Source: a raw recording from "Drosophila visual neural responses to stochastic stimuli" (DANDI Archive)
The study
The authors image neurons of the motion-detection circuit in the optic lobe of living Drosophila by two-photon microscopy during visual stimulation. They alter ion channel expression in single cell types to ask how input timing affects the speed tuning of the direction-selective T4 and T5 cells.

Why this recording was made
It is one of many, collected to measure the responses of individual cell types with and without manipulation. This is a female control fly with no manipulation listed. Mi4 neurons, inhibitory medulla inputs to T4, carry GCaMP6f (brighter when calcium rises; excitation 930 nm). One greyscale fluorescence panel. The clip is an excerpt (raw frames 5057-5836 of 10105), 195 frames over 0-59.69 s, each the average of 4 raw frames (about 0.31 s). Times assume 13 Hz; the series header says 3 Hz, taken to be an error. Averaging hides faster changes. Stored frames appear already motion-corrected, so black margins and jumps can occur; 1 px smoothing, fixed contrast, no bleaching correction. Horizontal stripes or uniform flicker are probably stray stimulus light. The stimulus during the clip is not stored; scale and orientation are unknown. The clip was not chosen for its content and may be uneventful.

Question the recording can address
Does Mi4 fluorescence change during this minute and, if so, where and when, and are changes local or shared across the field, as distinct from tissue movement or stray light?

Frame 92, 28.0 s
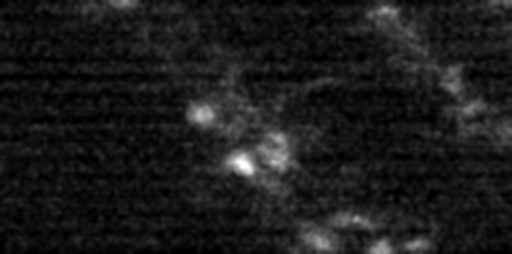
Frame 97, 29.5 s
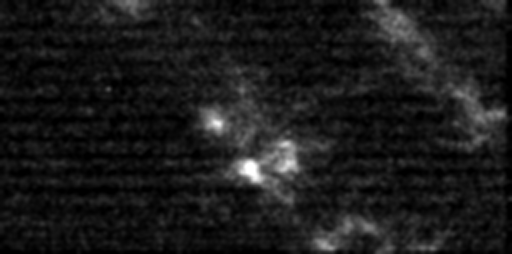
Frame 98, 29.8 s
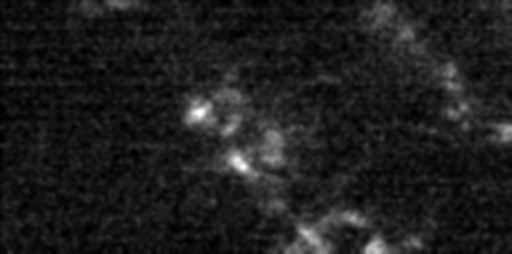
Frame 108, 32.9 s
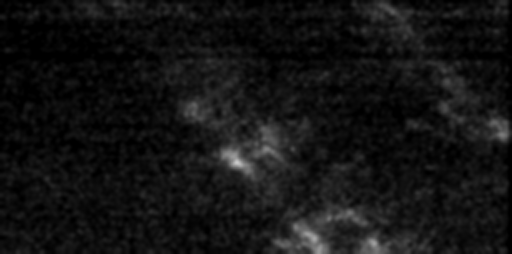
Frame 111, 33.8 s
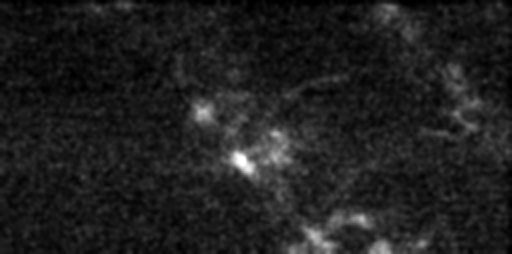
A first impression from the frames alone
Displacement and focus loss recur near the switch from steady screen to flicker. Seen: the arbors dim, smear or shift together at about 22.2-22.8, 32.9, 42.8 and 52.6-52.9 s, each close to the replacement of stripes by bands, and the edge process enters view at the last three. Movement also occurs at other phases (26.2, 36.3, 48.9, 58.8 s), so chance coincidence is possible. Inference: flicker onset may trigger a behavioural or muscular reaction that moves the brain. If real, it would be a visually evoked movement, and would also exaggerate apparent calcium rises by lowering signal at flicker onset. Low calcium at the end of each steady period could contribute to the dimming but not to the displacement.

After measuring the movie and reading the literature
Fly brain image jerks as flicker begins
In one fly, the imaged brain tissue shifted sideways and dimmed for about a third of a second at five of six moments when the stray-light pattern changed from stripes to flickering bands (clearly at four, weakly at one), but the shift was not securely repeated in other flies and its cause was not filmed.

Three decisive tests could not be made: raw 13 Hz frames with their registration offsets, the rest of the session, and video of the body were not available. The claim is therefore limited to one minute of one fly.

Stray light marks a cycle of about 10 s, stripes then bands. I take the stripe-to-band switch as flicker onset; the stimulus itself is not stored. At five of six switches the tissue shifts left and dims, clearly at the four the reader cited (frames 75, 108, 140, 173) and weakly at frame 43; at frame 10 there is no dimming. At the last four, residual shifts are 6-10 enlarged pixels and dimming 22-28%. A process normally beyond the right edge enters view, whereas the frames before the last four carry a black right margin.

With automatically fitted onsets the leftward jerk gives p=0.009 and the dimming p=0.0002, but total displacement only p=0.059; after correction for 24 tests only the dimming stands. The two uncited switches are not significant alone, and similar movements occur at other phases. The opposite switch shows nothing in this fly. Light patterns do not fool the tracker.

Could processing have produced it? Averaging four frames can blur but, in simulation, in-plane jitter lowers brightness by at most 9%. Partly dark last columns show that raw frames with different corrections were mixed, so registration adds to the smear; it cannot by itself bring in tissue the scan did not record. The excerpt holds only six events, which leaves chance alive.

The dimming therefore needs axial movement, a real calcium fall, or both. A simple sharpness index did not fall, so focus loss remains indirect. Another fly dims with about one pixel of movement, and Mi4 brightness declines through the steady period, so part of the dip may be neural.

Repetition is poor. Displacement is nominally raised in two of five other movies, small or in mixed directions, and in none after correction. A motor reaction of the fly is a reasonable inference but was not observed.

Practically, a rise measured from the first flicker frame would look larger than it is, whichever the cause is movement; if the dip is neural, it belongs to the response. The source paper could not be opened, and its abstract is silent. Visually driven retinal movement and light-evoked locomotion are known in flies. What remains is a modest caution about one recording.

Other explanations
1. Chance alignment of frequent spontaneous movement: about 18%. For: weak uncited switches, movement at other phases, hypothesis noticed in the same data. Against: dimming p=0.0002 and leftward jerk p=0.009 with automatic onsets; band-to-stripe switch null.

2. Registration error triggered by the change of stray light: about 12% as the main cause. For: margins come and go around onset and frames 75, 108, 140 have partly darkened last columns, so raw frames with different corrections were averaged. Against: edge process reaches the last columns at 43 and 173 without a margin. Untested without raw frames.

3. Scanner or trigger artefact at trial onset: under 5%. Against: no consistent shift in other flies, but a shared rig is not recorded. Untested.

4. Mi4 calcium fall at the end of steady light or an OFF response: about 50% likely to contribute to the dimming. For: cycle brightness declines through the steady period; other2 dims with about 1 px of motion. Cannot explain displacement.

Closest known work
Nearest opened: PMC10103069 (passages): Drosophila move the retina by muscles in response to visual motion; in houseflies the muscle attaches to the orbital ridge, which surrounds the retina and part of the optic lobes. Same: visually driven movement near the optic lobe. Differs: no optic-lobe image displacement at flicker onset in the passages read. What is left as new is only that timing, in one fly.

PMC10135638 (opened, passages): sudden lights-off evokes locomotion in freely moving flies, reduced by repetition. Differs: no imaging. The main fly shows no weakening over six switches, though a minute is short.

PMC12214772 (opened, passages): brain motion confounds fluorescence in moving larvae. Differs: larva, not stimulus-locked.

PMC9088923 (not opened, abstract): motion correction in behaving mice; general method.

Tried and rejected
Sharpness index: not lower at onset, so it does not show focus loss. Rounded onset frames from the fit: gave weaker results in the main movie (total displacement p=0.04, leftward p=0.012, NCC p=0.20, dimming p=0.066), because several events fall one frame earlier; replaced first by hand-checked frames, then by automatic onsets with 2- and 3-frame windows. With the 2-frame window the automatic onsets gave p=0.065, 0.006, 0.035 and 0.0016 for total displacement, leftward, NCC and dimming. A first permutation script failed. Fixed-mask brightness exaggerated the last four dips (33-38% against 22-28% tracked). In-plane smear as the source of the dimming: rejected by simulation, reversing my earlier view. Tracking error from light patterns: rejected by injection.

